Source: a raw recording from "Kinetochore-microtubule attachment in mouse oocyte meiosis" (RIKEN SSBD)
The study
The authors film mouse oocytes in meiosis I to ask how the stability of attachments between kinetochores and microtubules is regulated, including the parts played by Aurora B/C kinase, PP2A-B56 phosphatase and bivalent stretching.

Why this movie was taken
It is one of a set comparing oocytes expressing mNeonGreen-Nsl1 (Nsl1 is a kinetochore protein), PP2A-B56ε-mNeonGreen, or the phosphatase subunit fused to Nsl1. Which one this oocyte had is not recorded; the file name lists only the two Nsl1 fusions. It was not chosen for what it shows. Left: confocal fluorescence, maximum projection of 17 planes 1.5 µm apart; green is the fusion, magenta is H2B-mCherry (chromosomes). Right: transmitted light, middle plane only. 60 frames, about 15.1 min apart, 0 to 891.4 min; 0.068 µm per pixel, 30 µm field. The stage at the first frame is not recorded. Depth is lost in the projection, and fast events fall between frames. Field jumps are probably microscope re-centring. Images are smoothed (gamma 0.8, fixed contrast per channel); bleaching is uncorrected; one frame is missing and black.

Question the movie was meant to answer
In an oocyte expressing one of these fusions, how do the chromosomes and the green signal behave over time, and does chromosome behaviour differ between the fusions?

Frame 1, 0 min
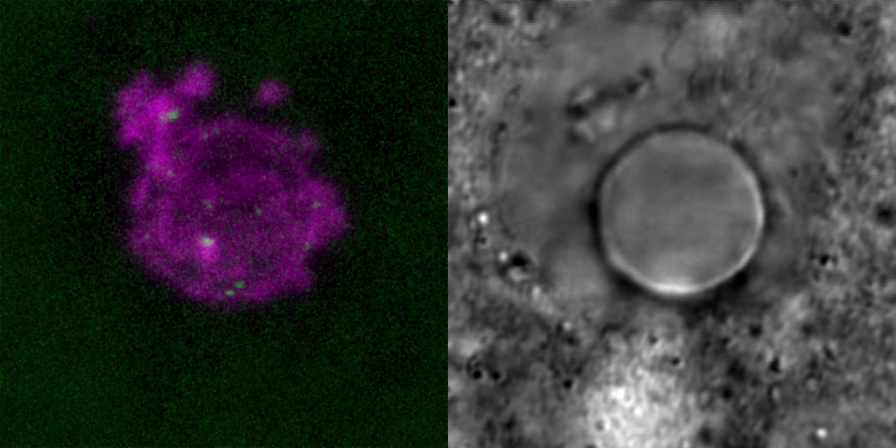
This is a fully grown mouse oocyte still in prophase I, just before meiosis resumes. Its nucleus, the germinal vesicle, holds 20 bivalents, each a pair of homologous chromosomes joined by crossovers and sister cohesion. Transmitted light shows the clear, organelle-poor nucleoplasm, bordered by granular cytoplasm, around a smooth nucleolus about 11 µm across. The nuclear envelope is therefore probably intact. H2B-mCherry marks chromatin wrapped around the nucleolus, with clumps extending from one side, resembling the "surrounded nucleolus" state that in other work accompanies transcriptional silencing and readiness to mature.

The green fusion already forms a few small foci on the chromatin, probably centromeres, some of them clustered. Its faint haze seems weaker around the chromatin than farther out, as if much of the protein were still cytoplasmic.

Normally, the envelope breaks down, bivalents condense, and a spindle self-assembles without centrosomes. Microtubules capture kinetochores, and wrong attachments are released when Aurora B/C phosphorylates outer kinetochore proteins. PP2A-B56 opposes this, stabilising attachments as bivalents stretch. Fusing the phosphatase subunit to Nsl1, part of the Mis12 complex, should hold it at kinetochores and might stabilise attachments too early. Which Nsl1 fusion this oocyte carries is unknown, and no spindle attachments can yet be judged.

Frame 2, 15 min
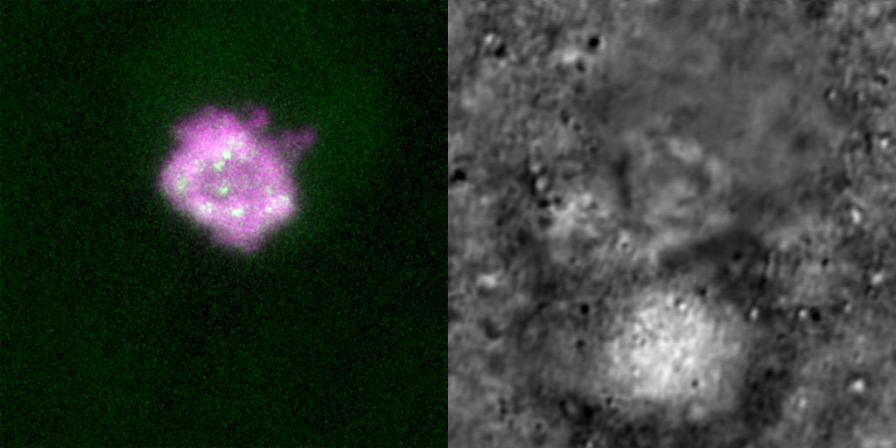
The oocyte has resumed meiosis: germinal vesicle breakdown fell within this interval. The sharp nucleolus and most of the clear nucleoplasm are gone, though a smooth patch beside the chromatin is probably nucleoplasm that organelles have not yet invaded. In other work, rising Cdk1-cyclin B activity disassembles the lamina, nuclear pores and nucleolus together, and 15 min sampling hides their order here.

The chromosomes have drawn in from about 16 to 9 µm across, and H2B-mCherry is brighter as the chromatin packs closer. They still surround a dimmer centre, probably the site of the dissolved nucleolus. Individual bivalents cannot be resolved.

The fusion now coats all of the chromatin, which excluded it a frame ago. Envelope loss has probably given the cytoplasmic pool access to chromatin, and the haze is now slightly stronger around the former nucleus, fitting this entry. Kinetochore foci stand out on this coat only a little more than before, so specific kinetochore loading is at most beginning; compaction within the imaged depth also adds brightness. Either Nsl1 fusion could behave this way. Spindle assembly should be starting, but microtubules are unlabelled.

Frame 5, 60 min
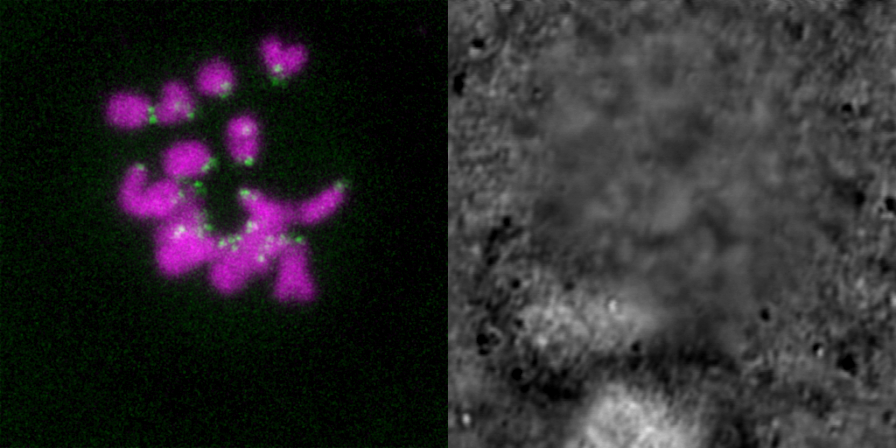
The oocyte is in early prometaphase I: it has condensed and individualised its bivalents and is spreading them, probably over a growing ball of microtubules. The chromosomes first closed into a solid mass about 10 µm across by 30 min, filling the former nucleolar space. Rod-like bivalents emerged by 45 min, and by 60 min the set spanned roughly 16-18 µm, with several separate and the rest curved around a chromatin-free gap.

The fusion has mostly left the chromatin arms it coated at 15 min, and its foci now sit mainly at chromosome ends, fitting mouse telocentric centromeres. Kinetochores stand out almost twice as strongly as at 15 min, so they are probably concentrating it. Around the gap, many kinetochores face inward and arms point outward. In other work, microtubules push arms to the spindle surface, forming a "prometaphase belt". Some bivalents show paired foci on one side, perhaps sisters or both homologues; few look stretched, so stable bipolar attachment is probably still rare.

The smooth zone has persisted and now surrounds the chromosomes, so it probably reflects organelle exclusion by the assembling spindle more than uninvaded nucleoplasm. The fusion's haze is lower in this frame, but transmitted light dips with it, so a change in imaging is more likely than degradation.

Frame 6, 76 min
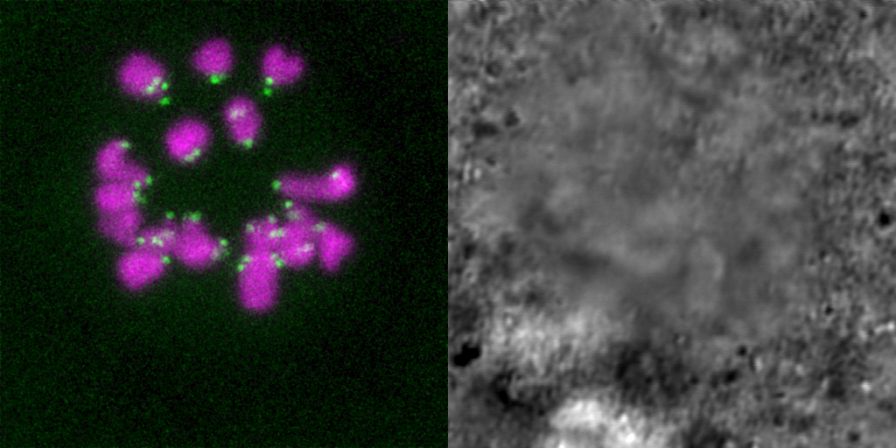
The oocyte is moving its bivalents outward into a prometaphase belt. The chromatin-free centre widened from about 3 to 8-9 µm, while the whole set stayed roughly 17-18 µm across. The bivalents therefore mostly cleared the interior and pulled apart from the crowded cluster, rather than spreading much farther. Growing microtubules and chromosome-arm motors probably drive this, although the spindle is unlabelled. Two bivalents that appear inside the ring may lie above or below it, since depth is lost.

Most peripheral bivalents now point their kinetochores toward the centre and their arms outward. Several foci project past the H2B-mCherry edge, perhaps because microtubules pull on them, which fits early lateral or one-sided contacts. One elongated bivalent has foci near both ends, about 4 µm apart. It could be stretched between opposite poles, but overlap is possible. Most others remain compact, so neither widespread biorientation nor premature stabilisation is evident.

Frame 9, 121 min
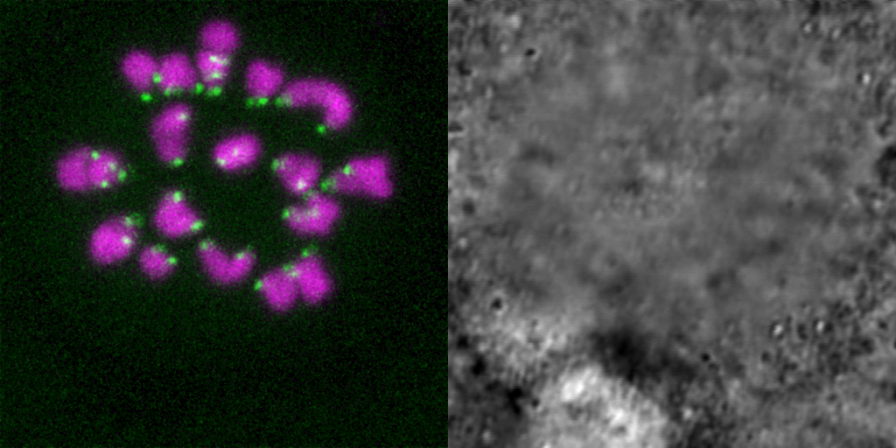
The oocyte is still in prometaphase, widening its belt and separating bivalents that had been clumped together. The set grew gradually from about 17-18 to 22 µm across one axis but only slightly along the other. Most bivalents can now be told apart, probably because growing microtubules and arm-based motors spread them around an enlarging spindle; the broad organelle-poor zone persists.

Bivalents still exchange positions: one interior bivalent joined the periphery, while another left a side cluster and moved inward. Their kinetochores mostly face the spindle interior, and several V- or U-shaped bivalents show foci at both tips, probably their two homologous centromeres. This suggests dynamic, mainly lateral or incomplete attachments rather than a settled metaphase plate, though depth is lost.

The elongated bivalent bent into a hook with both foci facing inward, about 3 µm apart, which weakens my earlier suggestion that it was stretched between poles. Bright foci persist at kinetochores, but premature stabilisation is still not evident, nor is the fusion's identity.

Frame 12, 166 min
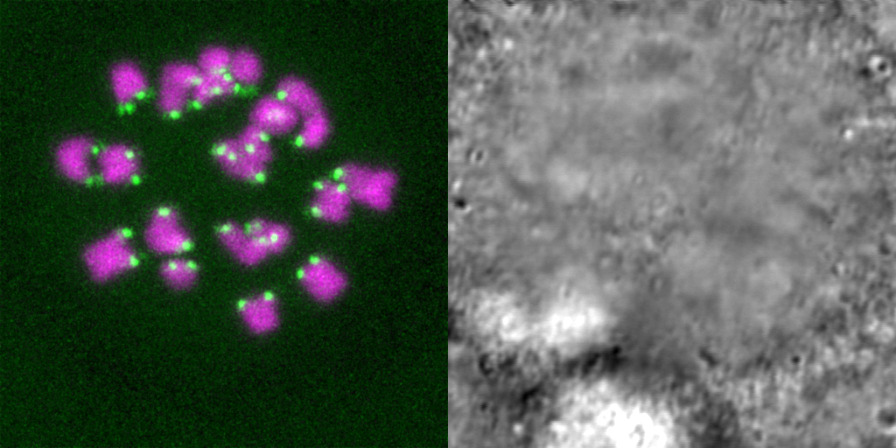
The oocyte remains in prometaphase: it keeps its belt at about 22-23 by 19 µm while rearranging individual bivalents within it. Belt expansion has therefore paused, but no metaphase plate has formed. The former interior bivalent moved outward beside the hooked one, and another moved in from the side. Two overlapping bivalents separated, and one drifted next to the V-shaped bivalent, so many attachments are probably still labile.

Many bivalents now show two discrete kinetochore foci, probably one per homologue with its sister kinetochores acting together. Both usually face the spindle interior, about 1.3-3 µm apart, and chromatin is not clearly drawn out between them. Microtubules may be engaging homologous kinetochores laterally, without strong opposing tension.

The fusion is brighter at kinetochores, and its haze rises throughout the field. The haze rises in step with transmitted light, so much of this is probably an imaging change; further kinetochore loading is possible, but neither loading nor new synthesis can be inferred from this frame. The fusion's identity remains unresolved.

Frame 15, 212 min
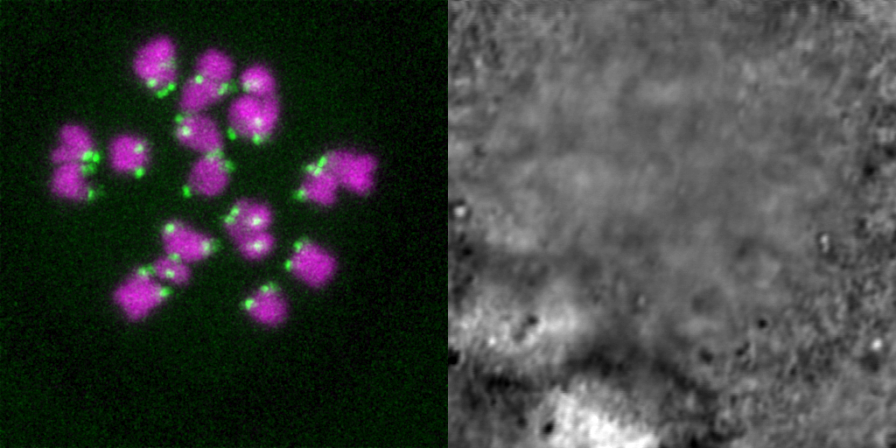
The oocyte is still in prometaphase: it holds its bivalents in a set of unchanged size, about 22 by 19 µm, but keeps reshuffling them, and no plate has formed. The upper cluster broke up. One bivalent moved roughly 2-3 µm down the edge, mostly in the last 15 min, to join a left-hand neighbour. Two overlapping interior bivalents separated into a chain, and the hooked one became compact or turned toward the viewer. Several lower peripheral bivalents barely moved, so attachments may be more settled there.

Most peripheral kinetochores still face inward, often as two foci on one side. A central bivalent and one below it carry foci at opposite ends, about 3 µm apart, which could be early bipolar contacts. Their axes differ, however, so they do not reveal a shared spindle axis.

Kinetochores keep bright fusion foci while the haze and transmitted light fall back together, so the kinetochore pool looks stable.

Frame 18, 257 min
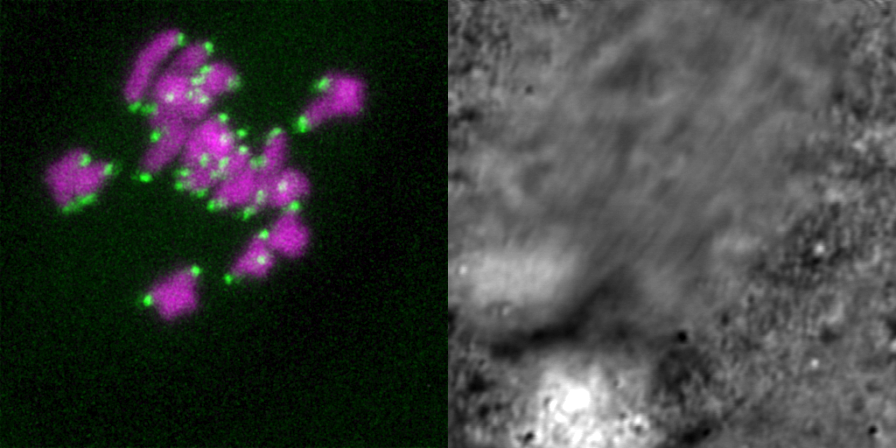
The oocyte is now bipolarising its spindle and congressing its bivalents, the first clear move out of the prometaphase belt. Little changed until 227 min. By 242 min bivalents had moved into the empty interior, and by 257 min most had gathered into a slanted band about 17 µm long, a loose early plate. One bivalent on the left and one at lower left still lie off the band on one side, and another lies off it on the opposite side.

Many bivalents now stretch roughly across the band, along a shared axis. The clearest is a thin rod with kinetochore foci at its ends, about 5.5 µm apart. Fine streaks in transmitted light follow a similar axis and are probably microtubule bundles. Opposite poles are therefore probably pulling homologous kinetochores while chiasmata resist. A spindle turning the ring edge-on could contribute to the band, but would not easily explain this elongation.

The off-band bivalents also have separated foci, so some may be bioriented but uncongressed. Alignment alone does not identify the fusion.

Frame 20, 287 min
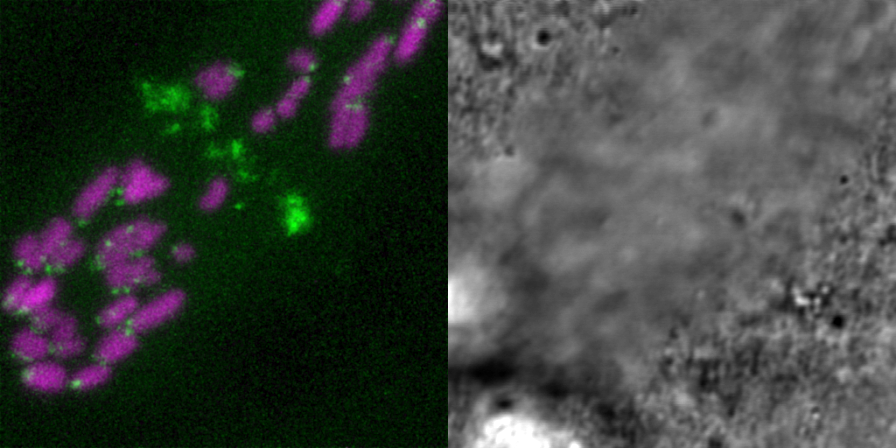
The oocyte has entered anaphase I: it separated its homologues within the last 15 min. At 272 min bivalents were strongly stretched along a shared axis, but still staggered in a loose plate. By 287 min two groups lie roughly 20 µm apart, one cut off by the field edge. APC/C activation and separase cleavage of arm cohesin probably released the chiasmata.

Several rods and small round pieces trail between the groups. These are probably laggards, perhaps including single chromatids, though an end-on chromosome would also look small.

The fusion has dimmed at kinetochores to about half its 257 min contrast and gathered in chromatin-free clumps about 12 µm across the axis, probably on the central spindle. In other cells PP2A-B56 works there with KIF4A in anaphase (PMC7108865). However, two of three other oocytes from the same day, in a set that mixes both Nsl1 fusions, show similar midzone clumps, so this does not point to one fusion; aggregation is possible.

Anaphase came about 4.5 h after envelope breakdown, against 7-9 h in other work (PMC6168559). The three other oocytes took about 4.5, 5.3 and 6.5 h, so the speed may largely reflect the strain or culture. Prematurely stabilised attachments or a weak checkpoint could contribute.

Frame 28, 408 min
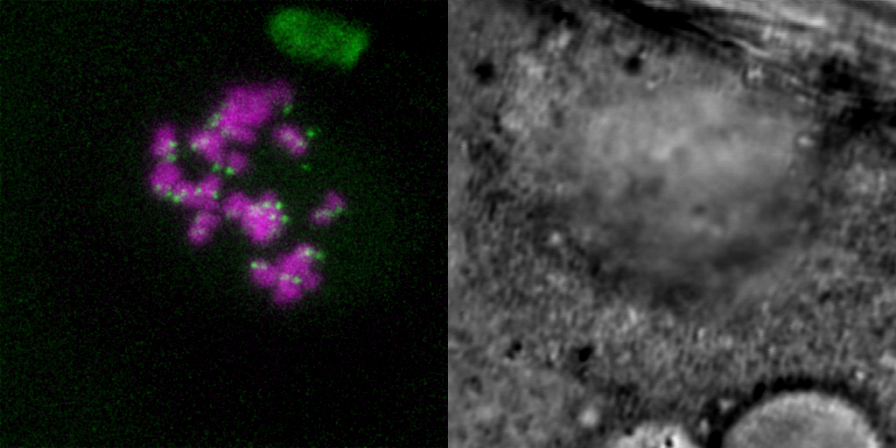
The oocyte has exited meiosis I and entered meiosis II, and is now in prometaphase II. The chromosome set it retained closed into a compact ring by 302 min and a solid mass about 7 µm across by 332 min. It loosened from 363 min, shedding one small chromosome from its edge by 378 min, and now spans roughly 13 by 15 µm. No nucleus re-formed in the sampled frames, consistent with Cdk1 activity dipping and then recovering without S phase. The chromosomes border a smooth zone, probably an assembling second spindle, and many kinetochores face it.

The fusion's kinetochore foci were weakest at 317-332 min and returned by 378 min as discrete, often paired dots, probably sister kinetochores now resolving. This suggests partial release and reloading as Cdk1 dips and recovers, although compaction also hid foci.

At 302 min the fusion still marked the midzone. The chromatin-free body about 7 µm long at the oocyte's edge is probably its midbody remnant, making random aggregation less likely. Fine parallel lines in transmitted light run past it from 393 min, probably membranes of the cleft toward a polar body, but extrusion itself is only inferred. Mis12-complex proteins also leave kinetochores at mitotic exit, so the earlier dimming does not identify the fusion.

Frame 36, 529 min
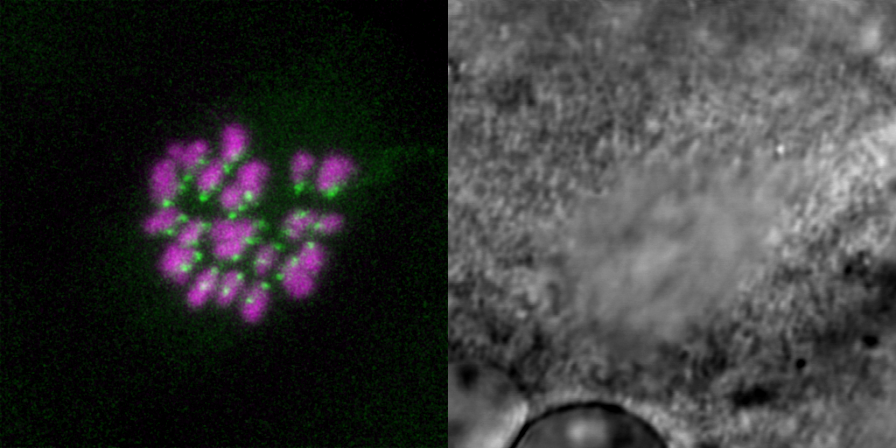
The oocyte is still in meiosis II, and has resolved its retained chromosomes from clumps into individual dyads (sister-chromatid pairs) arranged in a rosette. The dyads opened into a loose ring by 423 min, then reshuffled, while the set stayed about 14 µm across. Roughly 20 bodies can now be told apart, as expected for one retained anaphase set, but projection overlap makes that too uncertain to detect missegregation.

Many peripheral dyads point kinetochores inward and arms outward, as the bivalents did earlier, probably because second-spindle microtubules push arms outward while engaging kinetochores. No edge-on plate has formed, which fits continuing prometaphase II. However, a metaphase II plate seen end-on could look similar, with sister kinetochores overlapping in depth.

The fusion stays on kinetochores, and a diffuse signal on chromosome arms is now about twice as strong relative to H2B-mCherry as at 408 min. The presumed midbody remnant fades from a compact body to a faint streak, and the membrane lines beside it fade from 484 min. The cleft may be regressing, although both could have left the imaged depth. Dim H2B-mCherry masses hover just outside the set at 499 and 514 min, one of them a few micrometres from it. They are probably chromosomes of the other anaphase group, and with the cleft gone their separation from the oocyte is uncertain. The fusion's identity remains unresolved.

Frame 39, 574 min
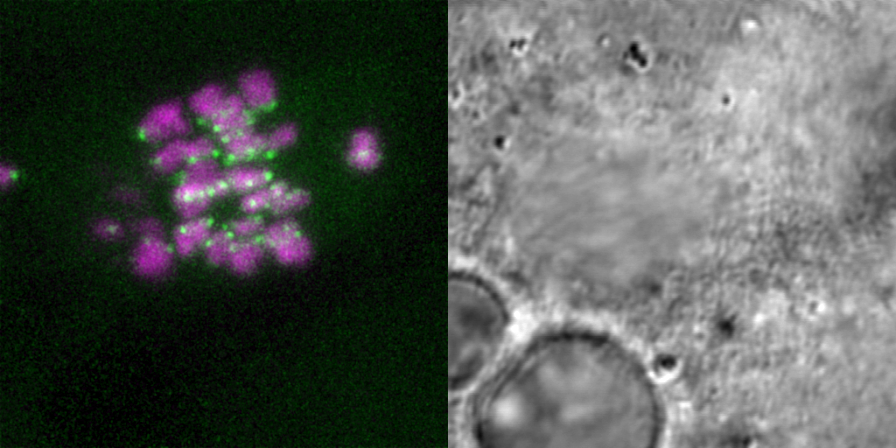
The oocyte is beginning to congress its dyads on the second spindle, but alignment is incomplete. The rosette broke up by 544 min, and by 574 min most dyads had gathered into a loose, thick band about 14 µm long and 11 µm wide. Many lie across the band, and several pairs or short rows of kinetochore foci follow the same direction. Opposite poles are therefore probably starting to pull on sister kinetochores, although overlapping dyads could mimic such rows. Faint streaks in the elongated smooth zone follow a similar axis. That zone was already elongated in plane at 529 min, so an end-on metaphase II plate now looks unlikely there.

One chromosome stayed out toward one side, now nearly 9 µm from the band's centre, while most others gathered. It may be attached to one pole only. Other H2B-mCherry bodies, some with foci, came into view beside the band from 544 min and lie on its opposite side by 574 min. They are probably chromosomes of the other anaphase group approaching the oocyte's own set: more kinetochore foci can be told apart than at 529 min, and no membrane is visible between them. Uncongressed dyads are an alternative, and the brighter imaging of this frame may exaggerate the gain. The fusion remains at kinetochores, without revealing its identity.

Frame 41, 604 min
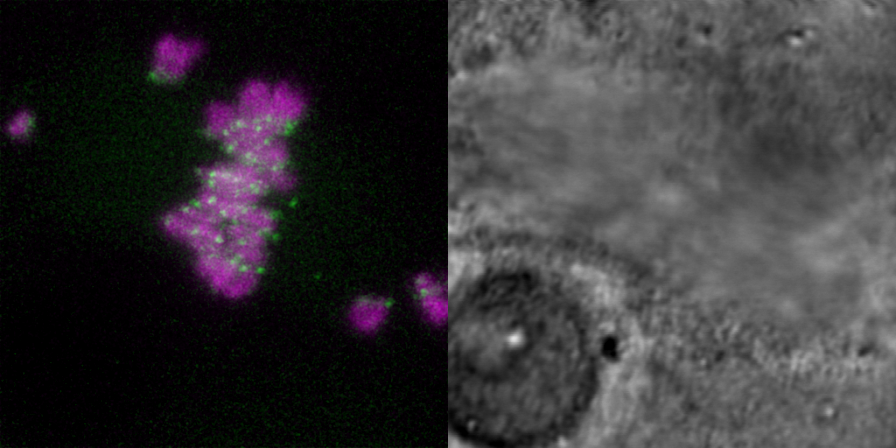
The oocyte has tightened its loose band of dyads into a metaphase II plate but has left several chromosomes unaligned. The plate is still about 14 µm long and has narrowed from about 11 to 6-7 µm, mostly by 589 min. A dyad that still projected from one face then appears to have rejoined it. Microtubules have probably captured most sister kinetochores from opposite poles and balanced their pull; the organelle-poor zone lies lengthwise across the plate, as a spindle would.

At least four H2B-mCherry bodies with fusion foci lie off the plate, two on each side. Some came into view only at 589 min, one pair beside a dim, out-of-focus neighbour, so they probably entered the imaged depth or field and need not have escaped from the plate. They could be dyads attached to one pole only, or late arrivals from the other anaphase group lying in the same cytoplasm; no boundary separates them from the spindle zone. An edge-on plate hides how many chromosomes it holds.

Kinetochore foci and haze are dimmer, but transmitted light also changed, so fusion loss cannot be inferred. Failed alignment could reflect poor error correction or late arrival, without identifying the fusion.

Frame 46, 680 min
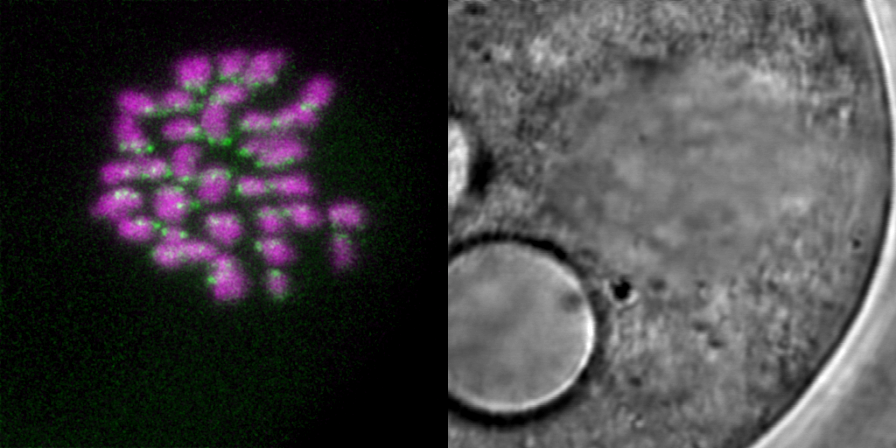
The oocyte now holds about twice as much chromatin in its second-meiosis array as it retained after anaphase I: the other anaphase group has probably rejoined it. Total H2B-mCherry signal and the area it covers have roughly doubled since 529 min, when the set was also spread in plane, and match or exceed the whole complement before anaphase. More than 30 bodies and well over 100 kinetochore foci can be told apart, against about 20 and 70. A late group of about five chromosomes came in from one side from 619 min and drew up to the main set by 680 min; others probably joined earlier, hidden in the edge-on plate. The polar body probably failed to seal off or was taken back, though the cleft was never seen to open. Premature sister separation would raise the count, but should halve each body without doubling total chromatin.

The second spindle has probably also turned toward an end-on view. The plate was still narrow at 619 min, broadened from 635 min, and now spans about 15 by 17 µm, while the organelle-poor zone became rounder. Rotation alone cannot add chromatin to an already spread set. Outliers on the other side left the field, one dimming first, so their alignment cannot be judged.

Several bodies form end-to-end pairs with kinetochore foci between them, perhaps dyads with splayed arms and joined centromeres. No two anaphase groups have formed. The fusion remains at kinetochores, still without revealing its identity.

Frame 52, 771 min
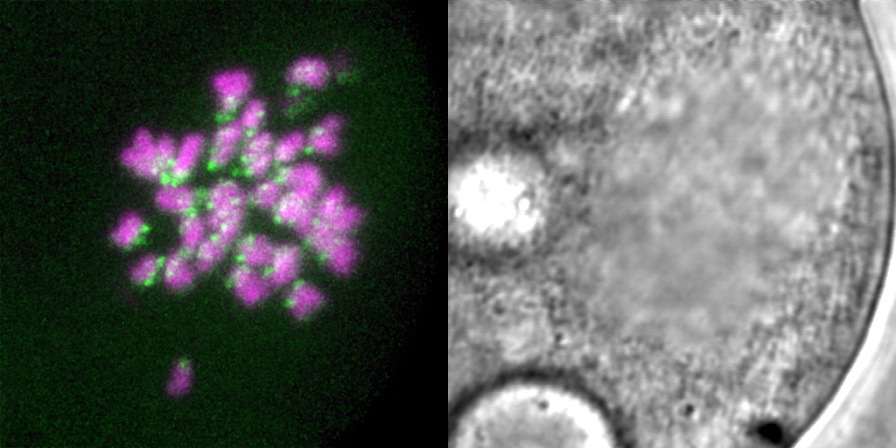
The oocyte remains in meiosis II without entering anaphase, and its dyads have shifted from an evenly spaced array into uneven clusters. Little changed until 725 min beyond local reshuffling. By 740 min neighbouring dyads had bunched together, and by 771 min gaps separated the clumps, although the main set still spans about 17 µm. Peripheral dyads mostly keep their kinetochores facing inward, so microtubules probably still hold them.

Tilting of the spindle could overlap dyads in projection: fewer bodies can be told apart than at 725 min, each is brighter, and the total chromatin has not fallen. Some real loss of alignment could contribute, and a spindle carrying roughly twice the usual number of dyads may align them less evenly. The organelle-poor zone persists, arguing against spindle collapse.

A small chromosome with fusion foci, about 12-13 µm from the set's centre, appeared dimly at 740 min, nearly vanished, then returned brightly. It probably moved through the imaged depth, and alignment remains incomplete. It could be a dyad or a single chromatid.

The fusion persists at kinetochores; its brighter haze at 771 min coincides with brighter transmitted light, so new synthesis cannot be inferred.

